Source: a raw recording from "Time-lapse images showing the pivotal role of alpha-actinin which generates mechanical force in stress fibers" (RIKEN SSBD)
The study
The authors compare C2C12 cells expressing an shRNA against all four alpha-actinin isoforms (a knockdown, not a knockout) with cells expressing a non-targeting shRNA. They use confocal time-lapse of myosin IIA and actin in stress fibers, FRAP of GFP-actin, and phase-contrast migration movies on glass or soft gel.

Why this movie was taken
It is one of several recordings in a single-cell migration assay comparing knockdown and control cells on stiff and soft substrates. This one shows live knockdown cells seeded sparsely on a fibronectin-coated 2.3 kPa polyacrylamide gel and grown overnight. Grey is phase contrast only (Nikon BioStation IM, 37 C, 5% CO2); there is no fluorescence. One panel, 25 frames, 10 min apart, 0 to 240 min; 0.441 µm per pixel, field 353 x 265 µm. No stimulus or drug is recorded. Of seven focal planes 2 µm apart, one is shown throughout. Contrast is fixed, so bright halos can clip; drift and background are uncorrected. Whole-field brightness changes are probably instrumental.

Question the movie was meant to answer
How do alpha-actinin knockdown myoblasts move and change shape on a soft substrate over 4 hours?

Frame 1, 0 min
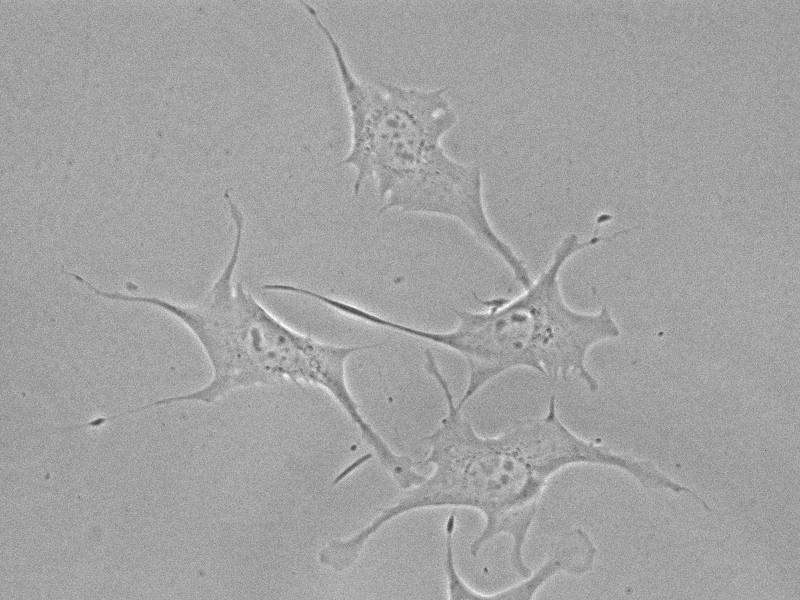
These C2C12 myoblasts, depleted of the alpha-actinins, are spread and adherent but mostly lack a single obvious front. Myoblasts normally crawl by pushing out actin-rich protrusions, gripping fibronectin through integrin adhesions, and pulling the body and rear forward with myosin II. Alpha-actinin crosslinks actin filaments in stress fibers and helps link them to adhesions, so its loss should change how contractile force is organised and passed to the substrate. A 2.3 kPa gel also yields under traction, which in many adherent cells limits adhesion growth and spreading. The movie tests how cells move when both conditions combine.

Four cells lie almost wholly in the field, with part of a fifth below. Each sends out several long, tapering processes from a flat body, and the edges between them curve inward, as expected when a contractile cortex is held at a few anchored points; some tension therefore probably remains. Small flared tips on the lowest full cell and the partial cell could be local lamellipodia, while thin, dark-tipped processes may be retracting tails, but one frame cannot give direction. Intact nuclei with distinct nucleoli and perinuclear granules suggest healthy interphase cells. Some processes meet or overlap neighbours, so contact may influence movement. Phase contrast does not resolve the stress fibers, and no control is shown here.

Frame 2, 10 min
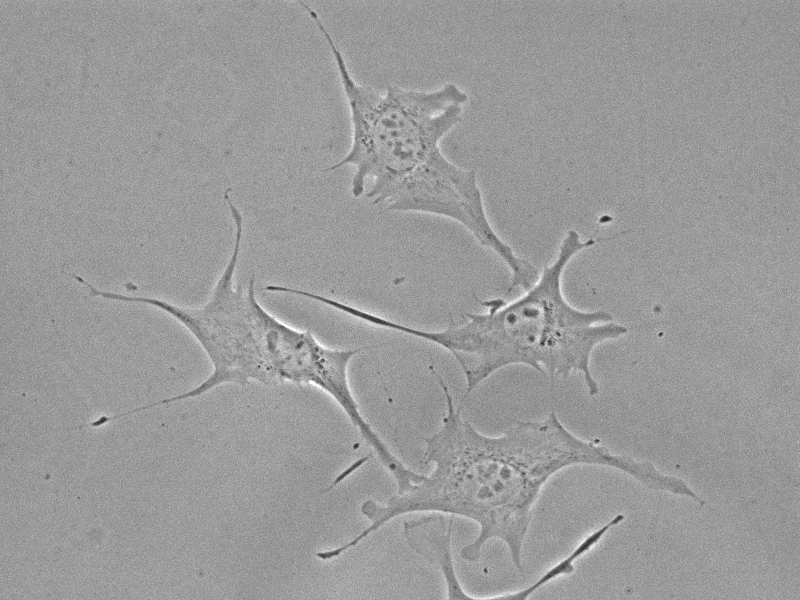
The knockdown cells turn over their protrusions within minutes, so the actin machinery for building and collapsing lamellipodia still works. The partial cell shows this best: its thin, dark-tipped process has opened into a broad, flat fan beneath the lowest full cell, while its flared process has become a narrow, dark (thicker) rod. The rod's tip lies farther out, so the lamella probably advanced before collapsing between frames. The earlier idea that dark-tipped processes are retracting tails therefore needs correcting: at least one could become protrusive again.

The lowest full cell likewise loses its flare to a thin, dark tip still at nearly the same place, and grows a small lobe farther up that process. Local Arp2/3-driven protrusion and myosin-driven collapse probably alternate between arms.

Two cells already move their bodies. The left cell's nucleus shifts about 8 µm toward the neighbouring cell while its outer tips stay put, suggesting internal pulling against persistent anchors. The middle cell's nucleus shifts about 6 µm away from its long dark process, so it too is being pulled to one side. The nuclei of the upper and lowest full cells hardly move.

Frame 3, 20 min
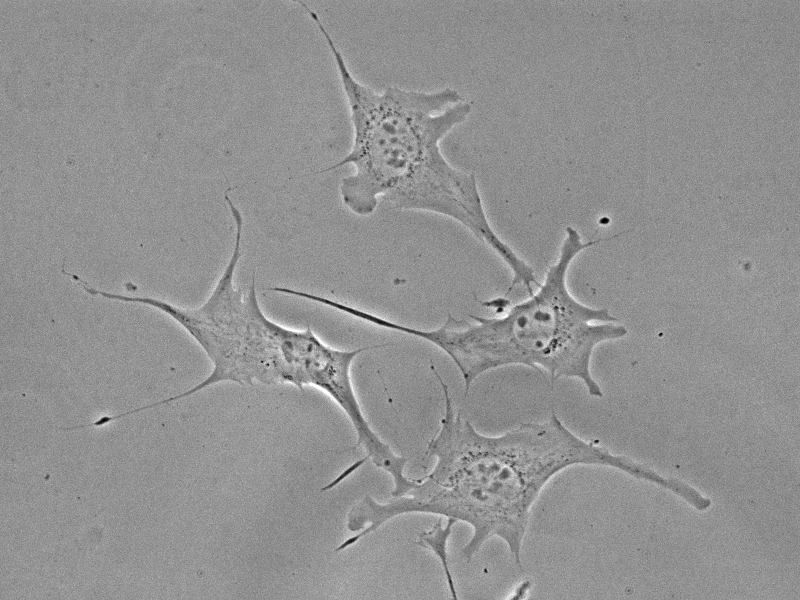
The partial cell now withdraws both visible arms. The dark rod at its right retracts by roughly 50 µm, leaving a stub at the field edge, while the broad fan shrinks to a ragged, narrow process. So the thickened rod was a collapsing arm, and the fan beside it did not become a lasting front. A pull this long within 10 min probably means that the tip adhesions released and stored tension plus myosin contraction drew the arm in. The cell may be moving out of view, but its body is hidden.

The lowest full cell pulls its dark lower-left tip in by several micrometres as the neighbouring lobe enlarges, and its far arm changes from a taper to a blunt end. The upper cell spreads a rounded lamella from a formerly narrow process. Protrusion is therefore still redistributed locally. The left cell's nucleus moves another 7 µm or so toward its neighbour, while its far tips hold, which supports internal pulling against anchored processes. The middle cell's nucleus also gains about 5 µm in the same direction as before, away from its long dark process, so its shift is becoming sustained.

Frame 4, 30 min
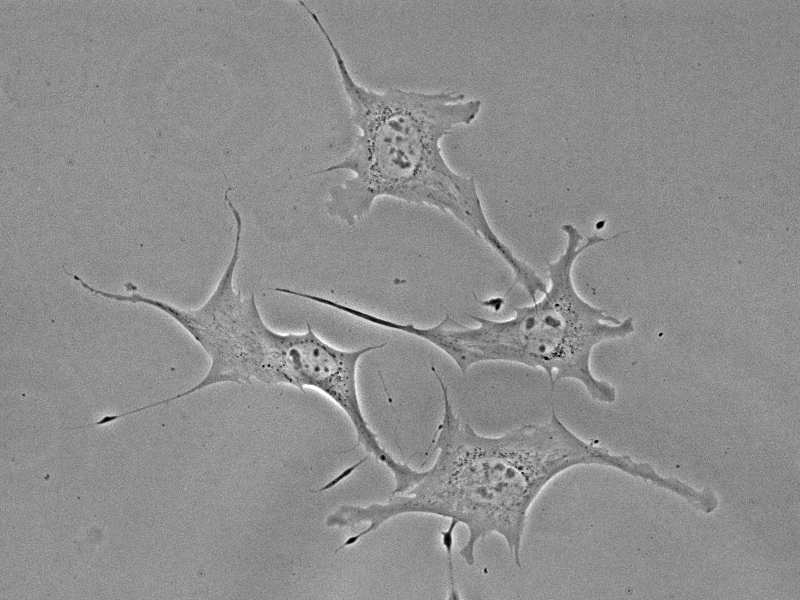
The middle cell is beginning to look polarised. Its nucleus shifts another 3–4 µm away from the long dark process, making about 12 µm in 30 min, as the arms on the opposite side lengthen slightly and one tip broadens. The dark process's tip has crept only about 5 µm in that time, so this process is probably a contractile tail that stretches or slowly releases behind the body, though half an hour does not establish lasting migration.

The lowest full cell extends its left lobe by roughly 10 µm, while the dark tip beside it stays put. Actin-driven advance and anchorage can thus coexist micrometres apart, probably under different local adhesion and contraction. Its far arm develops a ruffled edge. The upper cell's rounded lamella turns ragged as it spreads, suggesting uneven protrusion.

The partial cell's former fan collapses into a dense knot on a thin thread, completing its loss as a front. The left cell's nucleus moves another few micrometres toward the process touching its neighbour, while its outer tips barely follow, so the anchored rear probably still restrains it.

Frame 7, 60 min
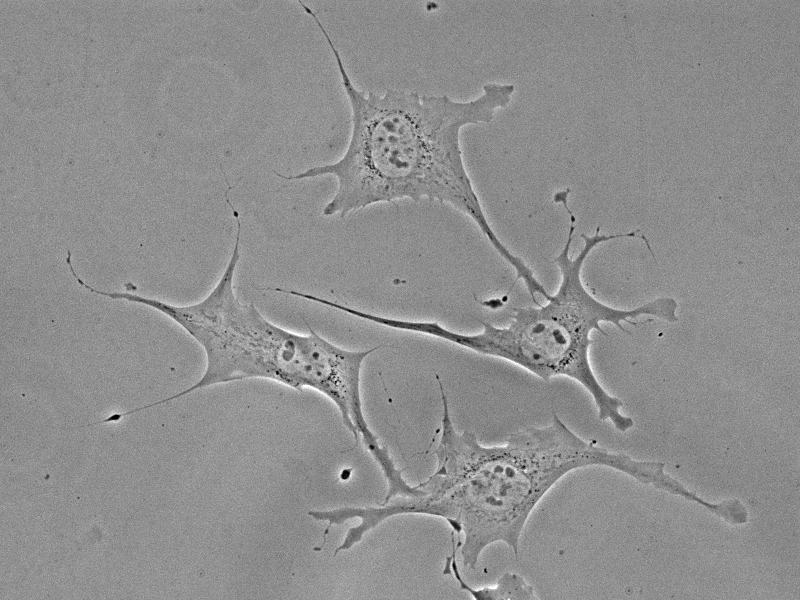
The cells keep redistributing protrusion among arms, but longer arms do not yet translate into travel. The middle cell's right-hand arm gains about 20 µm, while its upper arm collapses to a beaded thread. Its lower arm flares, thins and broadens again as it lengthens. Yet its nucleus, which had been leaving the tail, gains only about 2 µm in that direction and slips about 5 µm sideways toward the lower arm. The tail tip holds while thick cytoplasm draws toward the body. Persistent rear adhesion and competing fronts probably limit translocation.

The upper cell similarly extends one arm by nearly 20 µm as its opposite, ragged lamella shrinks to a compact corner. On the lowest full cell, a once thin, dark tip flattens again, confirming that narrowing is reversible.

The left cell's nucleus stalls with a slight backward shift, so its earlier advance was not sustained. The partial cell spreads a new lamella into view. Beside the left cell, a tethered spindle abruptly rounds between 50 and 60 min; it is probably a cell fragment losing anchorage.

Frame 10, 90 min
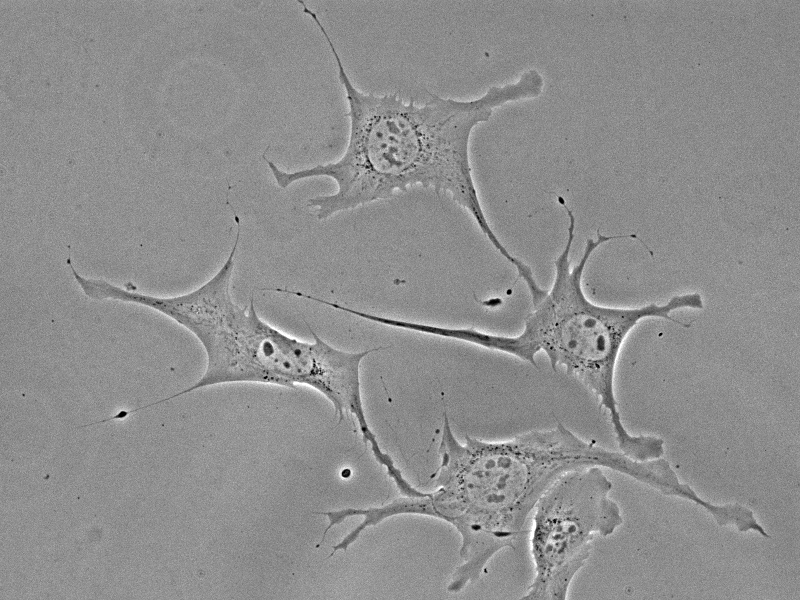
Two cells now turn protrusion into travel. The cell entering from below pushes a broad, single lamella about 45 µm forward in 30 min, and once its nucleus comes into view it follows by about 12 µm between 80 and 90 min. The machinery for persistent crawling therefore survives the knockdown, at least for a while. Its old collapsed arm swings along as a knotted tether.

The middle cell's nucleus advances roughly 18 µm, mostly by 80 min. Its body then leaves the tail base, while the tail tip holds and the forward arms lengthen. Myosin contraction probably pulls the body toward firmer front adhesions, so the fixed tail did not prevent translocation, as I had suggested. Its lower arm now reaches the lowest full cell's far arm.

The left cell reverses: its nucleus retreats about 8 µm from its neighbour, and an outer process I had called the anchored rear opens into a lamella. The upper cell protrudes on opposite sides while its nucleus stays put, consistent with balanced pulling.

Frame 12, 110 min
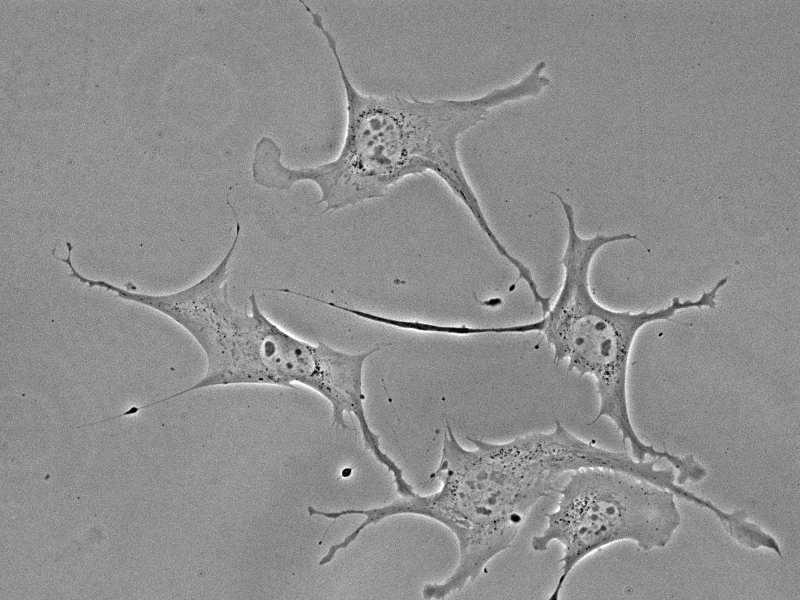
The crawling cell keeps its polarity and turns. Its nucleus advances another 18 µm or so in 20 min behind a broad lamella, but the front stops gaining ground toward the lowest full cell's arm and spreads alongside it instead. Contact probably suppresses protrusion on that side, although spontaneous turning is possible. Its rear narrows to a thick, dark tail, as expected when contraction outpaces adhesion release. The knotted tether comes away from the crawling cell and rounds into a ball that stays over the lowest full cell; whether it is taken up or only rests there cannot be told.

The lowest full cell also responds: its nucleus shifts about 7 µm away from the newcomer, toward its own lower processes, one of which lengthens. Contact, pulling from those processes or both may cause this.

The middle cell's burst does not continue: its nucleus moves only about 3 µm, though its body clears the anchored tail further. Its lower arm extends roughly 20 µm alongside the neighbour's arm, so contact has not halted protrusion there.

The upper cell's nucleus shifts about 6 µm, mainly after 100 min, as the process on that side opens into a rounded lamella. This hints that its balanced pulling is tipping. The left cell's outer lamella collapses to a dark, beaded process while its nucleus barely moves, so that reversal was not sustained.

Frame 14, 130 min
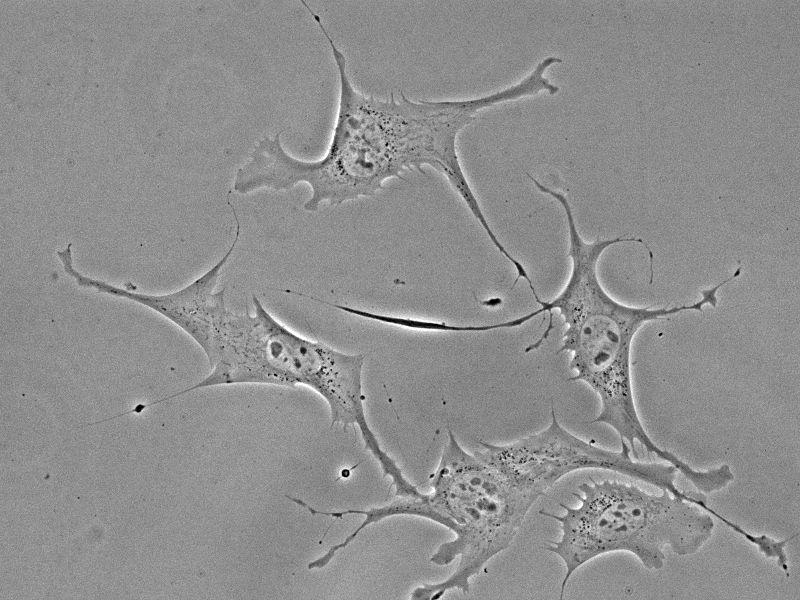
The crawling cell keeps its polarity for another 20 min. Its nucleus moves roughly 10 µm and its front about 15 µm along the lowest full cell's arm, while the edge facing that cell withdraws and leaves spiky retraction fibres. Its thick tail thins to a thread, so rear contraction still works without normal alpha-actinin levels. Moving along the arm fits contact-guided turning but does not prove it.

The arm itself collapses, mainly after 120 min: broad cytoplasm withdraws toward the body, leaving a dark, knotted thread whose end holds. Contact may have triggered this, but similar collapses occur without it.

The upper cell's polarity strengthens: its nucleus shifts another 7 µm behind a widening, ragged lamella, while its lower process thins to a beaded thread. Its opposite arm still lengthens slightly, so competition persists.

The middle cell extends its upper and lower arms by 12–14 µm, but its nucleus moves only about 3 µm. Its tail root thins, leaving thick cytoplasm behind near the anchored tip. The left cell's beaded process flattens again, another reversible collapse.

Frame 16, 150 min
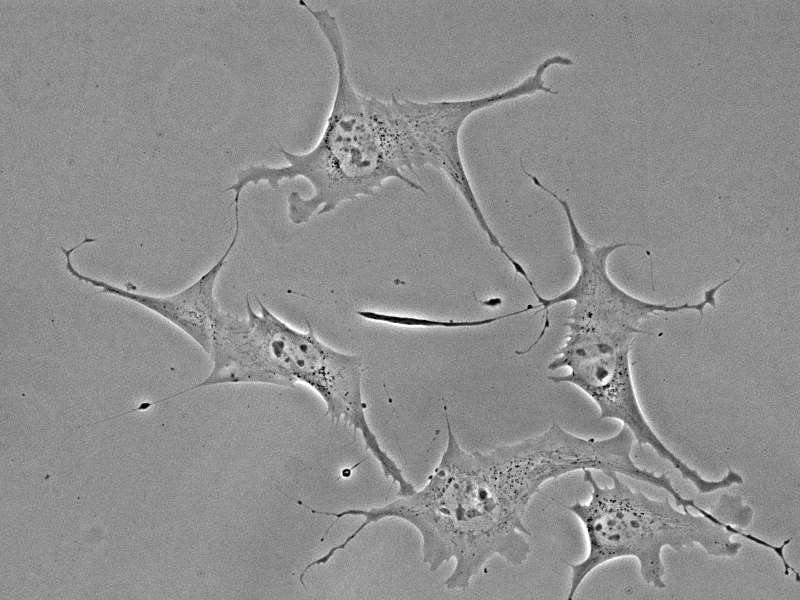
The middle cell's long-anchored tail lets go at its outer end. The thick part slides inward by roughly 8 µm over two intervals, and the thread beyond it is lost by 150 min, leaving a dark remnant, while only a thin thread still joins it to the body. Contraction probably overcame the distal adhesions. The cell's nucleus moves roughly 8 µm toward the lower arm, which narrows to a dark, hooked tip. Rear release may help, but that direction suggests pull along the lower arm.

The crawling cell loses its clean polarity. Its rear edge still contracts, but its nucleus stops advancing and slips about 4 µm, mostly sideways away from the neighbour's arm, as the smooth front splits into lobes. One flat lobe appears to cross the neighbour's collapsed arm, so contact is not an absolute barrier.

The lowest full cell replaces separate lower processes with a broad, lobed lamella. The upper cell's leading lamella meets the tip of the left cell's upper process at 140 min and by 150 min has shrunk to a ragged arm joined to it, and its nucleus advances only about 4 µm while its beaded upper process flattens again. Its polarity is faltering, perhaps because contact suppresses that front. The left cell barely moves.

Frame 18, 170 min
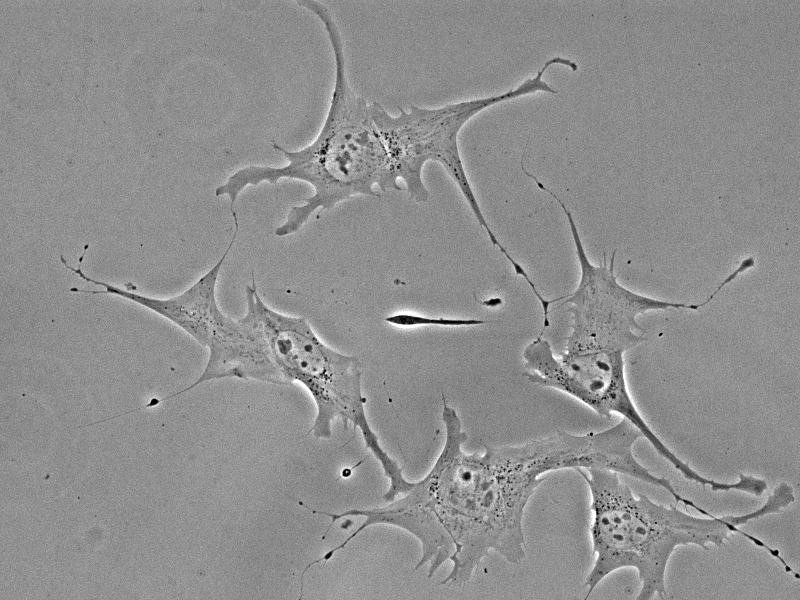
The middle cell loses its long tail as a working attachment. The thread joining it to the dark rod thins by 160 min and is unresolved at 170 min. The rod's far end draws in about 14 µm, but the rod stays behind, so the cell is probably shedding a piece that contracts by itself. The nucleus moves another 6–7 µm toward the lower arm, whose hooked tip reopens and advances about 12 µm. Yet the body also sends out a lobe on its former tail side, which fingers at 160 min then broadens, while the right arm collapses to a beaded thread with a terminal knob. Rear release thus does not enforce one front.

The crawling cell's nucleus edges forward by only a few micrometres. Its flat lobe becomes a narrow arm extending roughly 20 µm past the neighbour's thread, supporting crossing, while another lobe lengthens below. The upper and left cells mostly reshape, with little nuclear travel.

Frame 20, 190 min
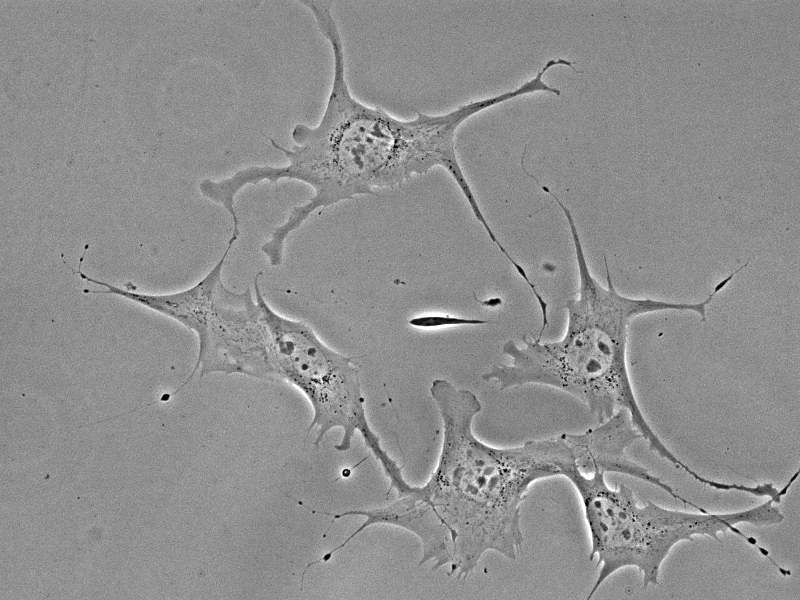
The middle cell reverses direction after losing its tail. Its former tail side pushes out two rounded lobes, which by 190 min spread into a ragged lamella reaching roughly 20 µm farther, while its nucleus retreats about 8 µm from the lower arm, whose flared tip collapses to a dark, ragged strand. Tail release therefore did not commit the cell to the lower arm; it probably freed that edge to become a competing front. The shed rod shortens by another 10 µm, further evidence that it contracts without the body.

The upper cell's nucleus also moves back by about 8 µm although both leftward arms lengthen, so protrusion again fails to carry the body. The crawling cell's nucleus shifts about 4–5 µm toward the lowest full cell as a narrow process reaches that neighbour's arm and seems to overlap it; fusion cannot be inferred. The lowest full cell widens its upper finger into a flat lamella. The left cell's nucleus hardly moves.

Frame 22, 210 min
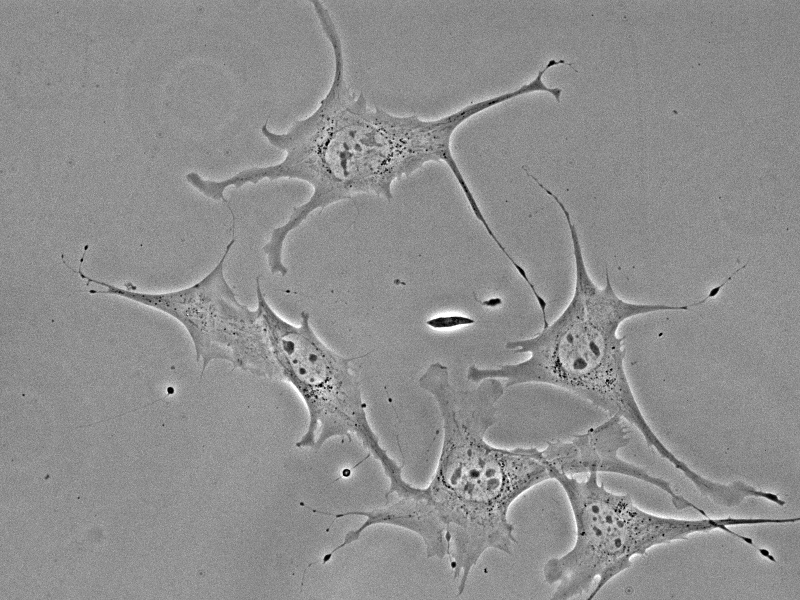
The middle cell keeps its new direction but loses its broad front. The lamella on its former tail side resolves by 200 min into two narrow arms, the longer gaining about 7 µm, while its nucleus follows by roughly 5 µm. Its right arm tapers and draws in, yet its lower arm reopens as a flat flare, so fronts still compete. The shed rod shortens by another 12 µm with both ends moving inward, which fits contraction within the fragment itself, probably by actomyosin.

The crawling cell mainly repolarises: its right arm collapses to a straight, dark strand, a new lobe spreads on the lower left, and the process overlapping its neighbour thickens and lengthens, with hardly any nuclear travel. The lowest full cell splits its upper lamella into two lobes, one nearing the middle cell's arm, while its lower lamella retracts.

The upper cell's nucleus shifts about 6 µm toward its lengthening left arms after 200 min, recovering much of its retreat. The left cell's nucleus barely moves, and the thread to its outer bead is no longer resolved.

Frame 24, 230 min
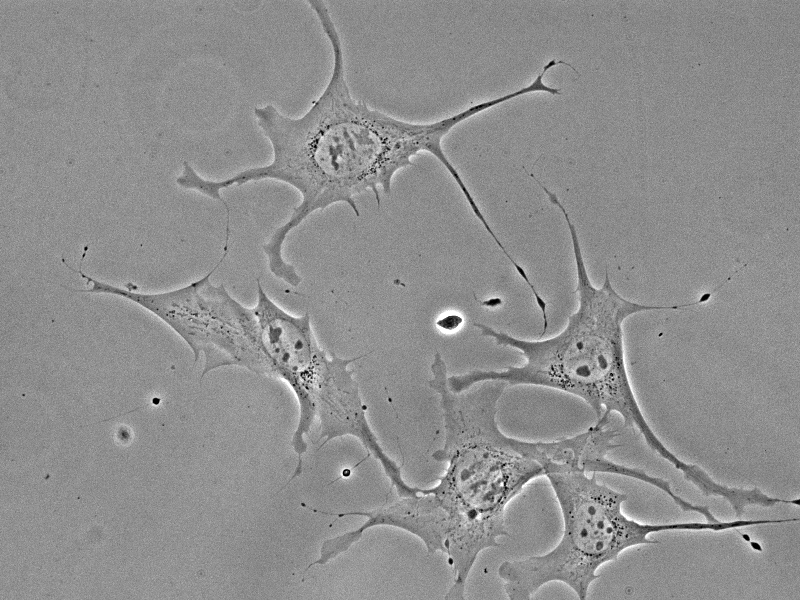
The crawling cell turns its new lobe into travel again. The lobe advances about 20 µm toward the lower left and the nucleus moves roughly 6 µm that way, while the opposite dark strand remains attached as a tail. A web between the neighbour's arm and the middle cell, which the lowest full cell had already spread before the overlap, frays into fingers; overlapping edges leave its ownership uncertain.

The middle cell still divides its pull. Both left arms lengthen, the upper by about 17 µm, and one now overlaps the lowest full cell's lamella, yet its nucleus moves about 5 µm toward the lower arm, by 220 min. That arm extends too and probably pulls harder. The shed rod shortens another 10 µm and begins to round up, consistent with contraction and lost anchorage.

The lowest full cell's collapsed arms recover: one beaded tip flattens after 220 min, and broad cytoplasm re-enters the far arm as its end beads draw in.

The left cell's long-stalled nucleus shifts about 9 µm away from its neighbour as an upper arm collapses, leaving a thread to the upper cell. Its outer bead moves back outward by about 7 µm along its remaining tether, fastest in the first 10 min, as if recoiling after the inner thread was lost. The upper cell's nucleus moves about 5 µm toward its spreading left side.

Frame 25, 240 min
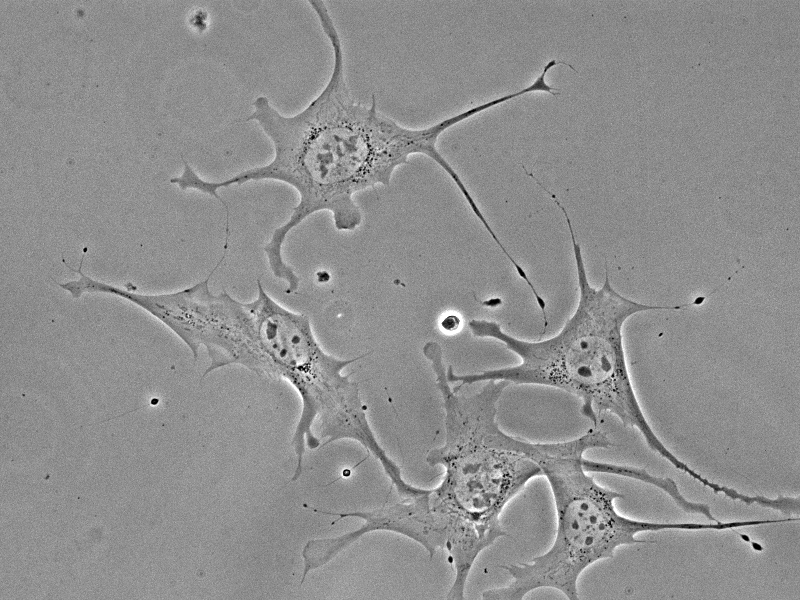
The cells end the movie as they have behaved throughout, with active protrusion and contraction but little coordination behind one front. The crawling cell's nucleus moves another 4 µm or so leftward, but slightly toward the lowest full cell rather than straight along its lower-left lobe, so more than one pull probably acts on it. The web beside the neighbour's arm draws back and a gap opens along that arm. The upper cell's nucleus shifts about 6 µm toward its left side, and a rounded lobe opens where its lower edge had been spiky.

The middle cell's nucleus holds although its arms change: the upper arm's thick cytoplasm withdraws by about 20 µm, leaving a beaded thread, and its two left arms swap blunt and tapered tips. The shed rod rounds up, supporting contraction and loss of anchorage.

Over 4 hours, alpha-actinin-depleted myoblasts can protrude, contract and crawl in bursts on soft gel. Competing arms and slow tail release probably limit sustained travel, but without controls neither knockdown nor softness can be blamed.

